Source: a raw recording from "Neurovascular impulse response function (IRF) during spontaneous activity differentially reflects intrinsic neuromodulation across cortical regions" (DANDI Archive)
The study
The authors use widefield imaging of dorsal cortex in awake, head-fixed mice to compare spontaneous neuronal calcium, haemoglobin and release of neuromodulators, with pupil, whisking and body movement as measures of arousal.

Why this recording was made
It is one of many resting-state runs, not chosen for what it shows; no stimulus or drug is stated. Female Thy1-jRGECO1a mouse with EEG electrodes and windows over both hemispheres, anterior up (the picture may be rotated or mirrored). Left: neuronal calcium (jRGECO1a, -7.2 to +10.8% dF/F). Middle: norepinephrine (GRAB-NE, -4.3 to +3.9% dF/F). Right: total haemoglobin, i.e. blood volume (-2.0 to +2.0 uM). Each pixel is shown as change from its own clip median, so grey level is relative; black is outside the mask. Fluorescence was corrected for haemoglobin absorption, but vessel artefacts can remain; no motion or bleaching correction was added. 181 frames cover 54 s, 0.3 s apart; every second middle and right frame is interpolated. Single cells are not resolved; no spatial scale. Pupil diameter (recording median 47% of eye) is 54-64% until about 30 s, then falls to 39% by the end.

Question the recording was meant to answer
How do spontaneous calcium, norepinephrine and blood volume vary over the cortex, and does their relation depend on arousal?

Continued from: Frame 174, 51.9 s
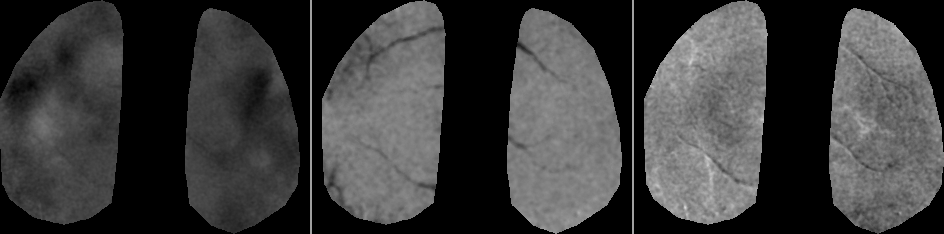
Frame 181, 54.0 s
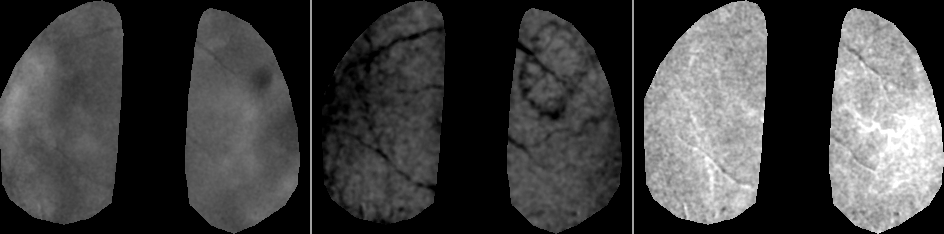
Excitatory neurons in right lateral cortex fire the strongest local burst of this stretch, and the vessels answer with a clear focal hyperaemia. The burst ignites at 52.5 s beside a deep anterolateral deficit, peaks near 10% at 52.8 s with no comparably strong left partner, and is over by 53.4 s. Local recurrent excitation or one-sided input is likelier than purely shared drive.

Blood volume dips at 52.8 s, rises over the burst territory by 53.4 s, while most other cortex is still below median, and reaches about 1.5 uM above median there at 54.0 s. This match in place, with an onset within about 0.6-1 s, strongly supports neurovascular coupling. The tortuous branches change from volume-poor to volume-rich, as dilating arterioles would. Right central cortex and the left hemisphere also fill by 54.0 s, so a body-wide component is superimposed.

The norepinephrine signal is briefly raised at 53.4 s and collapses on both sides by 54.0 s. Dark vessels point to haemoglobin absorption or movement, yet the fall is deepest in left lateral cortex and not over the hyperaemia, so a real decline, relaxing vessels as the pupil narrows, remains plausible.

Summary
Excitatory neurons, noradrenergic axons and blood vessels interact in this awake cortex, but none simply dictates the others. Neuronal calcium combines bilateral surges with local bursts and moving troughs, fitting shared drive shaped by local circuits. A frontal pause at 2.1-2.4 s spreads backward and reverses by about 4.2 s; strong bilateral activity follows at 6.6-6.9 and 9.6-13.5 s, with a smaller surge at 21.3-24.3 s. Deep troughs come at 32.1-32.4, 33.6-34.2, 38.7-39.6 and 51.3-52.2 s, and activity is generally lower and patchier late on, apart from brief bursts.

Two blood-volume rises clearly match preceding calcium in place, with lags of about 1 s: at 10.8-13.8 s and over right lateral cortex at 53.4-54.0 s. Smaller matches follow in right anterior cortex (33.6-34.2 s) and after the left lateral burst (42.0 s). Most large refills, as at 18.6, 35.4, 40.2 and 51.6 s, cross both hemispheres without a preceding local surge.

The norepinephrine signal usually mirrors blood volume at once. It is raised over tissue at 9-10.8 s and 24.6-26.4 s, after neuronal activity rises and, the second time, near the reported peak of body movement. It still swings widely after the pupil narrows.

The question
This movie answers it partly. Blood volume has two layers. Once each hemisphere's mean is removed, local volume follows local calcium by about 1.2 s (correlation 0.28, well above chance). The shared part instead moves against norepinephrine with no measurable delay at 0.6 s sampling (correlation -0.54). The local lagged coupling is equally strong before and after 30 s, so it shows no visible dependence on arousal here. Calcium and norepinephrine both average lower after the pupil narrows (calcium from +2.0 to -1.4%, norepinephrine from +0.5 to -0.5%), while mean volume hardly changes. There is only one transition and bleaching is uncorrected, so an arousal effect is suggested, not established.

Constriction cannot be cleanly separated from absorption. In a control mouse with a sensor that cannot bind norepinephrine, larger volume swings barely moved the fluorescence (-0.14% per uM, against -1.2 here), which argues against absorption as the whole story. But the strong inverse relation appears in another run of this mouse and not clearly in three other norepinephrine-sensor mice, so it may belong to this animal or its preparation. In other work, GFP alone reproduced a large part of GRAB sensor responses (PMC12119086).

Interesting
1. Vessels in both hemispheres repeatedly empty and refill within 1-2 s while the norepinephrine signal swings oppositely (18.0-18.6, 39.0-40.2, 51.0-51.6 s). The mirror breaks at 28.2-28.8, 43.8 and 46.8 s, so it is not pure absorption; volume also starts falling before norepinephrine rises at 49.8 s, so constriction is not the whole cause. Confidence: high in the pattern, low in the cause. Test: record blood pressure and movement, use a non-binding GRAB-NE in this same preparation, and block adrenergic receptors or silence the locus coeruleus.

2. Several calcium troughs start in anterior cortex and reach posterior cortex within about 0.3-1.2 s, most clearly on the left (2.4, 33.6, 37.8 and 50.1 s), though not all do (44.7 s). Withdrawal of shared drive may sweep from front to back. Confidence: moderate. Test: map trough direction across many runs with EEG, then silence thalamic or callosal input.

3. An equally large neuronal surge at 11.7-13.5 s failed to raise blood volume beyond the level left by the first surge at 10.2 s. Vessels may saturate, or norepinephrine may oppose dilation. Confidence: low, from one example. Test: pair optogenetic bursts at different intervals, with and without adrenergic block.

